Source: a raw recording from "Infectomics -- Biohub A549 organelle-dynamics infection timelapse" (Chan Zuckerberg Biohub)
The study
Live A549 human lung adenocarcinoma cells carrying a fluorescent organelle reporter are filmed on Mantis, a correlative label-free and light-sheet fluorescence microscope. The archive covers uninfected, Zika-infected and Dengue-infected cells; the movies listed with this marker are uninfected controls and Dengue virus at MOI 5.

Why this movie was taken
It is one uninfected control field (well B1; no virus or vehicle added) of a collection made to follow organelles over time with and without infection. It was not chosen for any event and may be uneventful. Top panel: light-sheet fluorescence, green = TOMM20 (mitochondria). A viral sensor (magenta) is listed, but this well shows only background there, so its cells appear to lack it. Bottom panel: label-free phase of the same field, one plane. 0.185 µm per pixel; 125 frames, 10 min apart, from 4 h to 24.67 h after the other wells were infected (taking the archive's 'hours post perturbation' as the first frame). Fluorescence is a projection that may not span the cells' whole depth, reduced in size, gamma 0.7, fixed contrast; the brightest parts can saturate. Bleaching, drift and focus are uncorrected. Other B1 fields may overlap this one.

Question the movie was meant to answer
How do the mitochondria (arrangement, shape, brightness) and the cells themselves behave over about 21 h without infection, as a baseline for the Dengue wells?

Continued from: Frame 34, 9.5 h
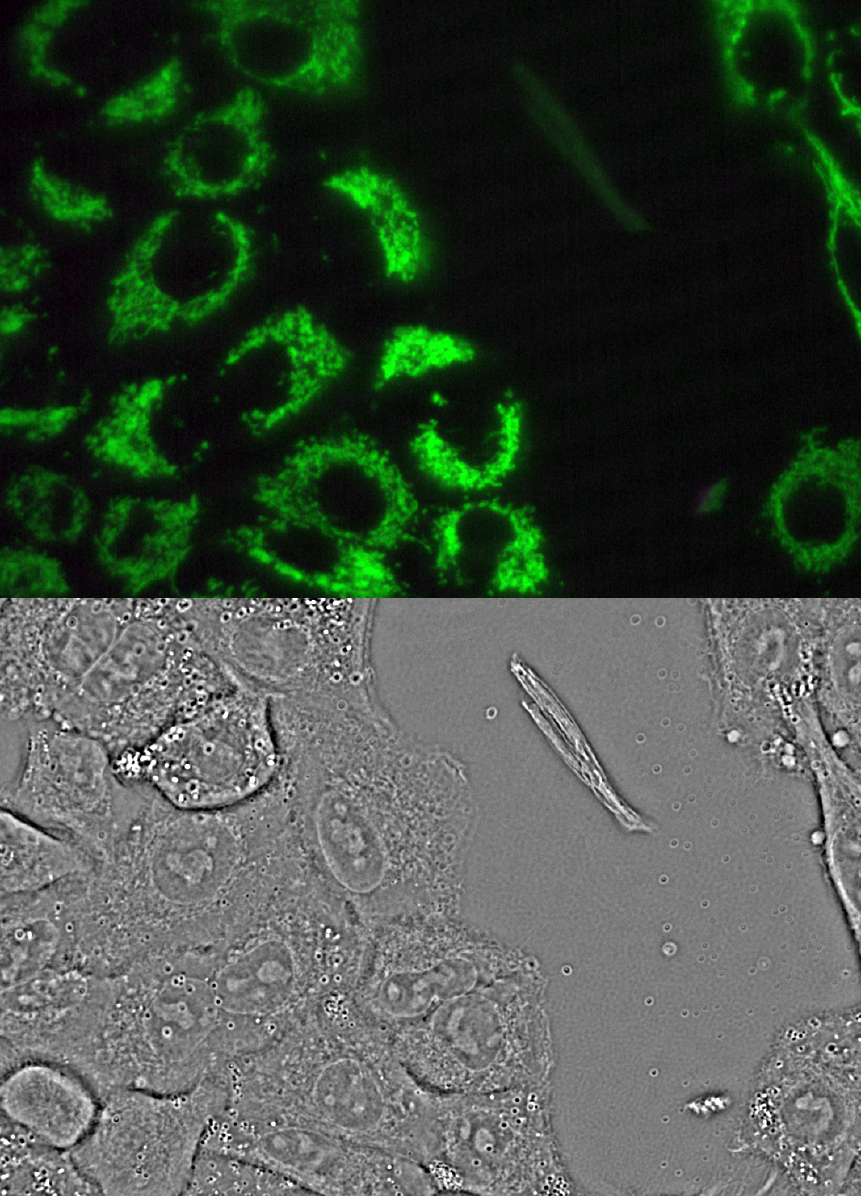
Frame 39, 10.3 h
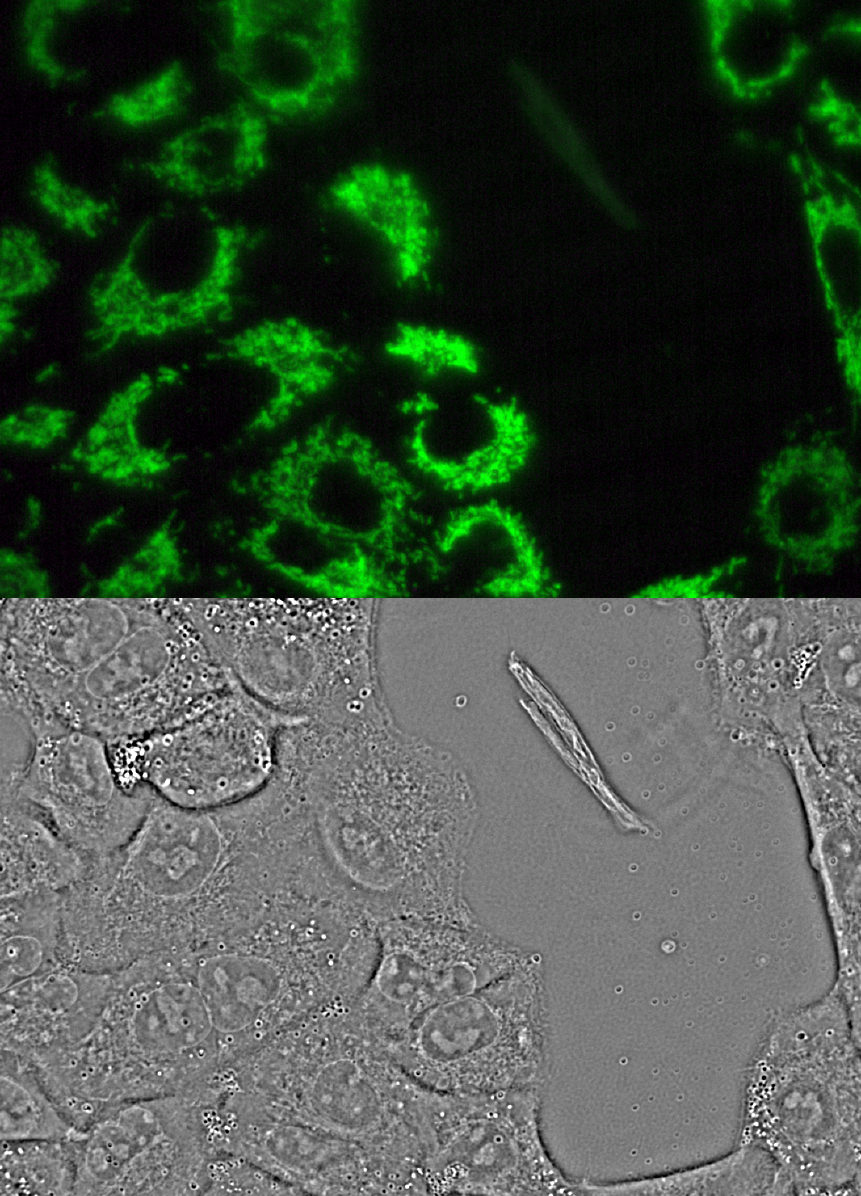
No new mitosis appears; the fifth pair is re-entering interphase. The right daughter opens its mitochondrial ring and gathers the network into a one-sided mass by 9.8–10.0 h, about 40 minutes after cleavage, much like the fourth pair. The thick left daughter also flattens, so its respreading was delayed rather than failed.

Cells bordering the gap remain motile. A cell lying mostly below the field, whose thin ragged lamella had already skirted the gap, bulges back in from about 9.8 h with a smooth concave margin. Its mitochondria follow closely, reaching view again by 10.0 h and filling in by 10.3 h, so the perinuclear network trails the advancing margin by little. The taut edge suggests contractile actin held between adhesions. Across the gap, the spindle cell broadens, and its parallel strands become a mesh around a nuclear void.

The two interior nuclei judged separate now abut again, with mitochondrial masses capping their outer sides. No boundary is visible between them, but one was clear at 8.5–8.8 h, so two tightly apposed cells with overlapping thin margins remain likelier than a binucleate cell. The gap-edge crescent thickens without clear lamellar advance.

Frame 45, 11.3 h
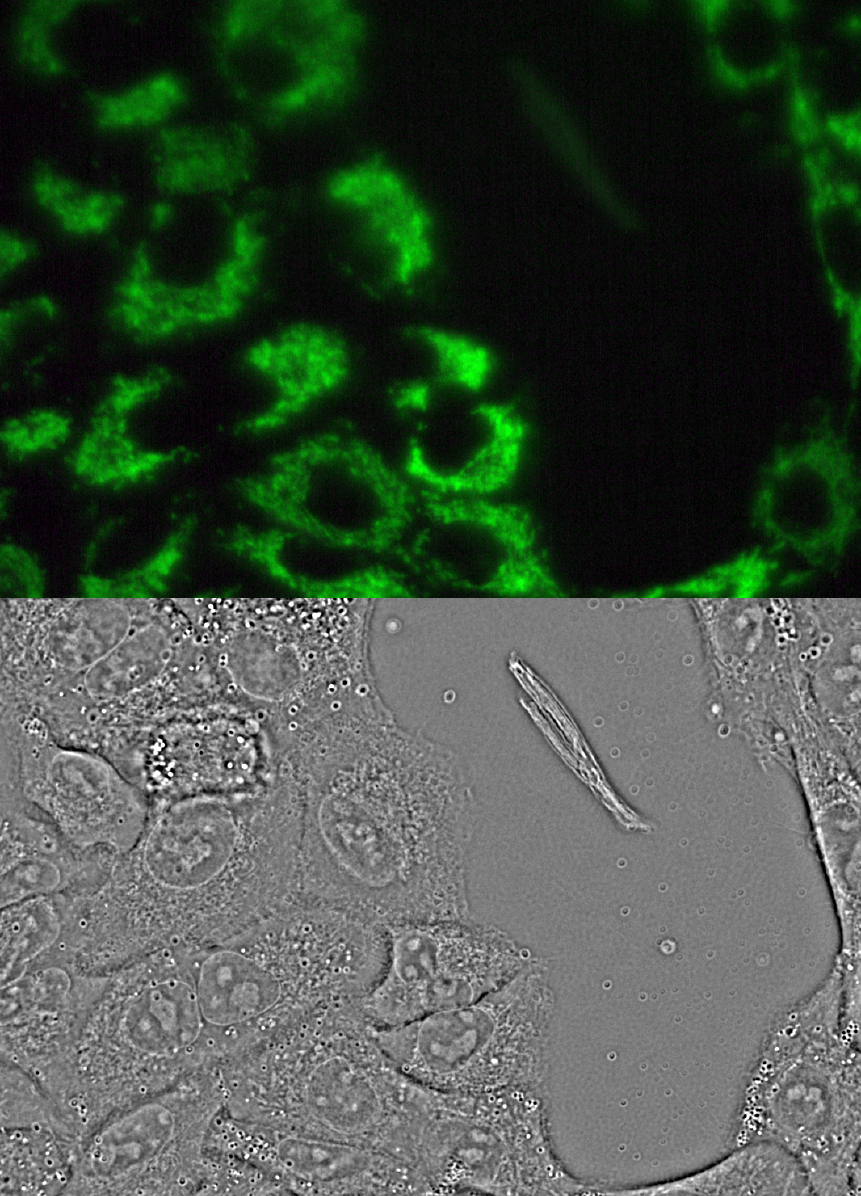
The granular cell, still undivided and only loosely attached, now rounds fully. It keeps its granule-filled point until 10.8 h, becomes a sphere with peripheral granules by 11.0 h and a tighter one by 11.2 h, then turns boxy by 11.3 h with granules concentrated at opposite ends. This resembles mitotic rounding followed by anaphase elongation, with vesicles excluded from the spindle midzone. No cleavage furrow or chromosomes are resolved, so contraction followed by respreading remains possible. Its mitochondria lose their clear ring, but defocus at 11.2–11.3 h makes it unsafe to call this fragmentation or dispersal.

Elsewhere, interphase layouts hold. The abutting interior nuclei keep mitochondrial masses on their outer sides, as sister-avoiding pairs do; the boundary seen between them earlier still favours two cells. In the first pair's upper daughter, the main mass leans toward the gap while a small cluster stays separate on the other side of the nucleus, so its network remains spatially split. The cell entering from below brings more mitochondria into view behind its concave margin, consistent with its perinuclear network following the lamella.

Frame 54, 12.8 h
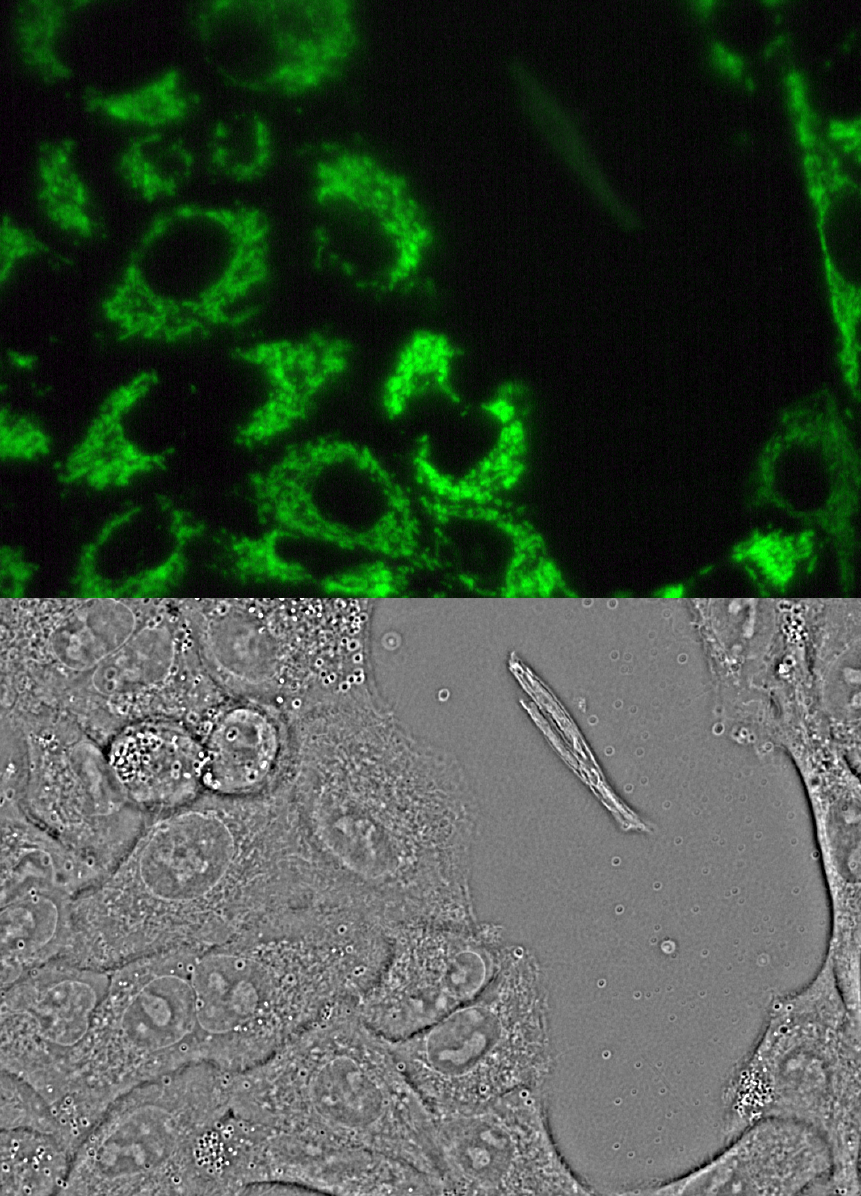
The granular cell was indeed dividing: by 11.5 h it has cleaved into two round daughters, so its boxy elongation at 11.3 h was probably anaphase. The division is asymmetric in cargo. One daughter holds most of the granules and the other few, perhaps because the vesicles had clustered at one pole, while both receive mitochondria that form rings around central voids by 11.8 h. Unlike earlier pairs, which flattened within about half an hour, these stay round for over an hour, so mitotic exit and respreading can separate. Poor adhesion, already evident in the mother, or crowding may be responsible.

In the first pair's upper daughter, the nucleus moves toward the gap while its split mitochondrial network passes through an arc at 12.0 h and consolidates behind it by 12.7 h, effectively swapping sides. An interior cell's crescent closes into a ring by 12.3 h and stays closed through focus changes, supporting real redistribution. The abutting nuclei still show no boundary, but thin overlapping margins would hide one in a single phase plane, so this does not strengthen a binucleate reading.

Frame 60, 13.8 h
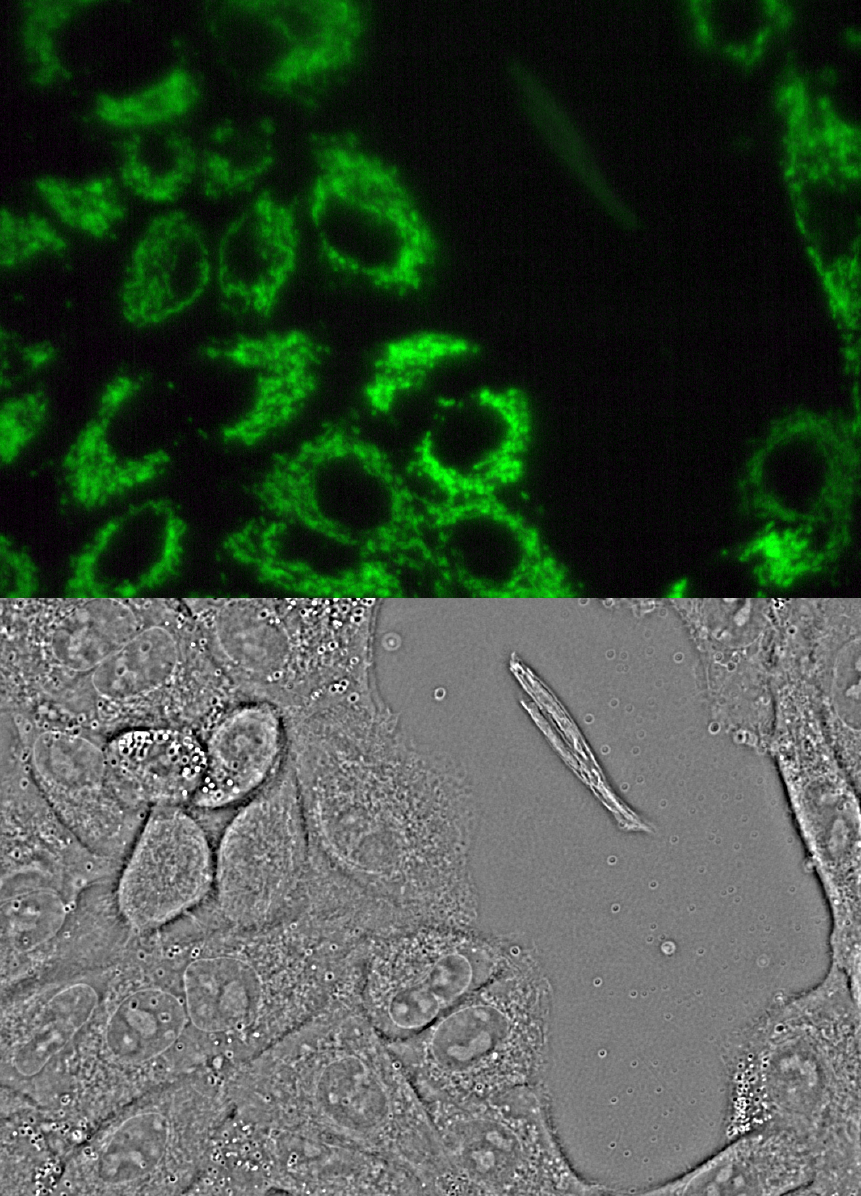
A seventh division occurs, in the interior cell just below the granular pair. The cell is still flat at 13.0 h, loses its distinct nuclear outline by 13.2 h as its margins draw in, and is a sphere on radiating retraction fibres by 13.3 h. It cleaves between 13.5 and 13.7 h, and the daughters are already angular and broadening by 13.8 h. Long perinuclear filaments become short, dispersed pieces around a clear centre, probably the spindle region. Both daughters inherit mitochondria, which line elongated voids by 13.8 h, so early perinuclear recovery again takes only minutes.

The granular daughters begin to lose their roundness but stay thick about two hours after cleavage. Their new neighbours respread quickly despite being beside them, so poor adhesion now seems likelier than crowding alone.

In the first pair's upper daughter, the nucleus shifts back from the gap and the mitochondrial mass becomes a cap facing away from its sister. The large gap-edge cell's crescent extends thin arms into a nearly closed ring, so even this persistent polarity is reversible.

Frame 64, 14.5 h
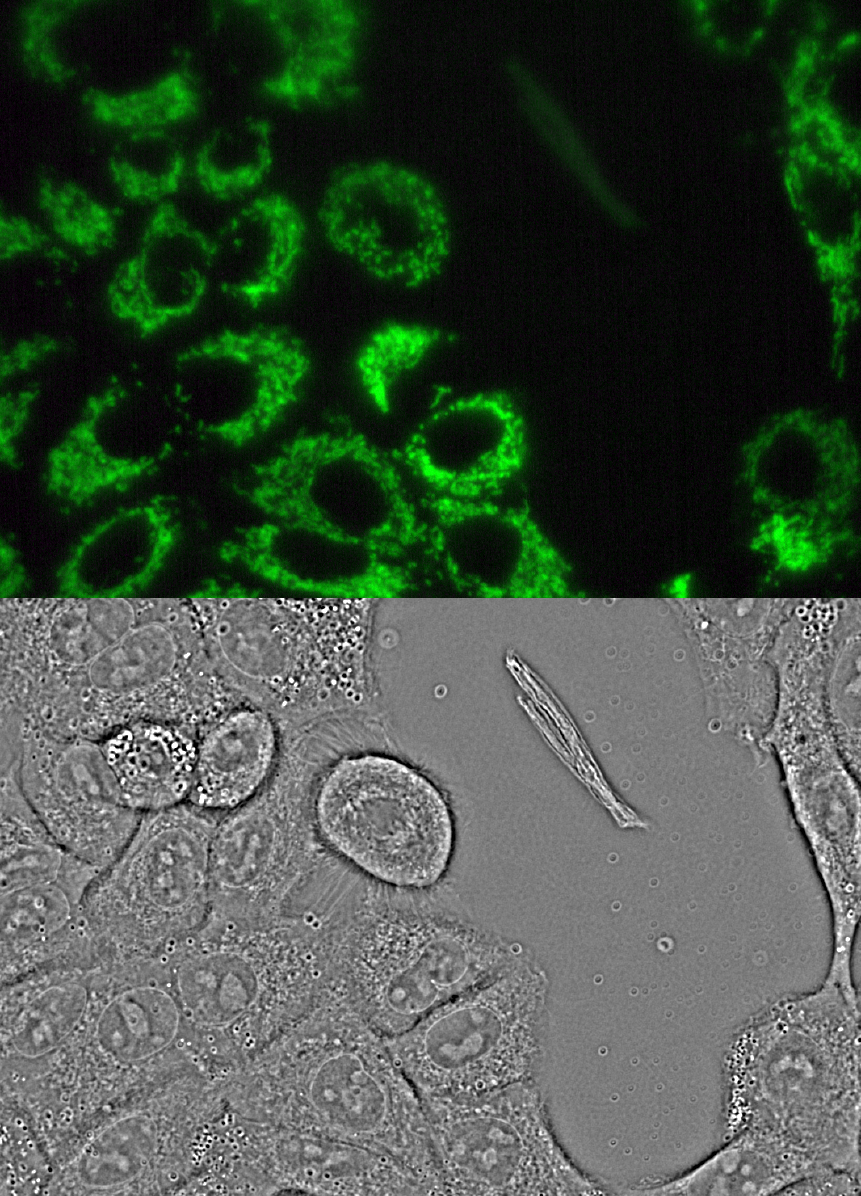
The large gap-edge cell enters mitosis, the eighth cell here to do so. It is flat at 14.0 h, pulls in its broad lamella by 14.2 h and is nearly round on radiating retraction fibres by 14.3 h. Its long filaments break into short pieces while the margins are still withdrawing, probably through Drp1-driven fission, and at 14.5 h they ring a clear centre likely holding the spindle. It has not cleaved. The ring it began to form by 13.8 h may therefore have been a premitotic rearrangement, weakening my reading of ordinary polarity reversal.

The seventh pair is flat with nuclei and nucleoli by 14.2 h. Their mitochondria collect on sides facing away from each other, while a few filaments still cross the left daughter's void. The granular daughters stay thick almost three hours after cleavage, yet their mitochondria now form one-sided crescents, so network polarity can return without full spreading.

Across the gap, the spindle cell draws out a thin process carrying a mitochondrial strand.

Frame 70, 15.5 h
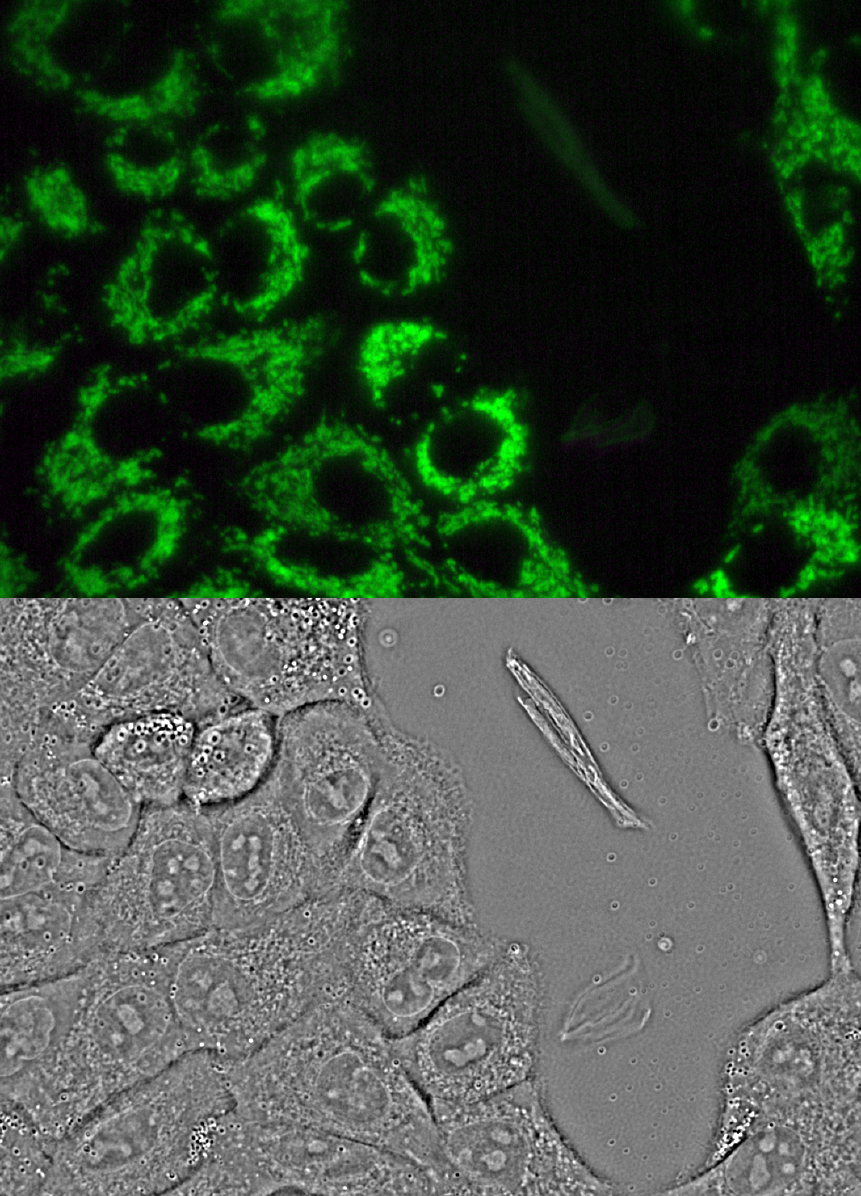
The gap-edge cell cleaves between 14.5 and 14.7 h, and its daughters rebuild an interphase layout within the hour. Respreading is unequal: the daughter facing the gap is already angular at 14.7 h and pushes out a broad lamella by 15.0 h, while its sister, tucked against the sheet, stays taller until about 15.2 h. Free substrate probably favours the faster spreading.

Both inherit short mitochondrial pieces, which form rings around nuclear voids by 15.0 h. By 15.5 h nuclei and nucleoli are distinct, and the gap-facing daughter's mitochondria mass between nucleus and lamella, repeating the mother's original crescent. Mitosis had dispersed that layout, so cues from the free edge may re-establish it, although facing away from the sister, as in earlier pairs, predicts the same position.

The granular daughters remain thick nearly four hours after cleavage, keeping their crescents. Across the gap, the spindle cell's process persists but loses its visible mitochondrial strand, perhaps through retraction toward the cell body or a focus change.

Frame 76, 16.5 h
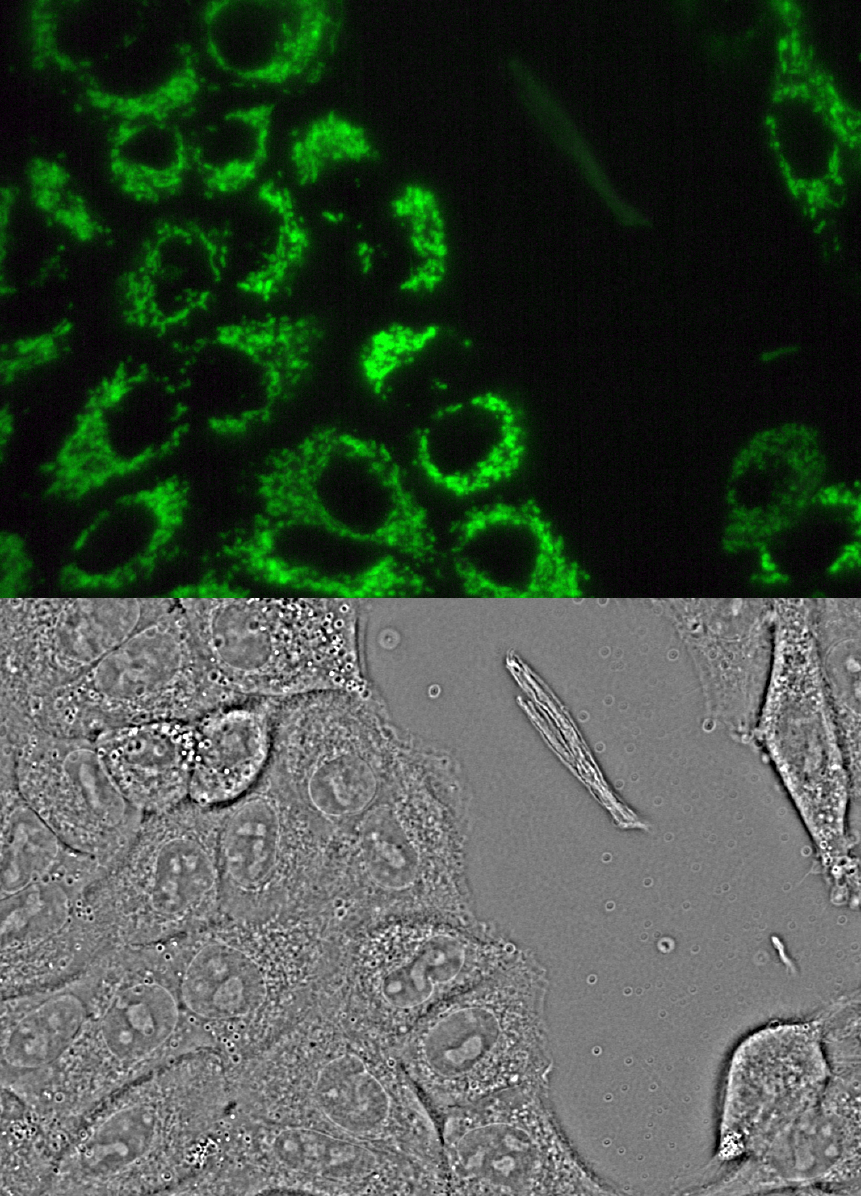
Across the gap, the spindle cell loses its tether to the cell below. Its thin process still bridges the two at 16.2 h, but is gone by 16.3 h, leaving a blunt, beaded tip that fits tail detachment or breakage followed by elastic and actomyosin-driven recoil. The lower cell, drawn up to a peak at the bridge, then contracts into a thick dome by 16.5 h. Its mitochondria become finely dispersed around a shrinking void, so it may be starting mitotic rounding; recoil alone remains possible, as no chromosomes or furrow are visible.

The eighth pair polarises further. Mitochondria bridging the inner sides of both nuclei thin from 15.8 h, leaving caps facing away from the sister and a few isolated pieces. This persists through the 16.2 h defocus, supporting real redistribution.

The left granular daughter finally flattens, almost five hours after cleavage, with its granules massed towards its still-thick sister. Slow spreading was therefore delay, not failure, in at least one.

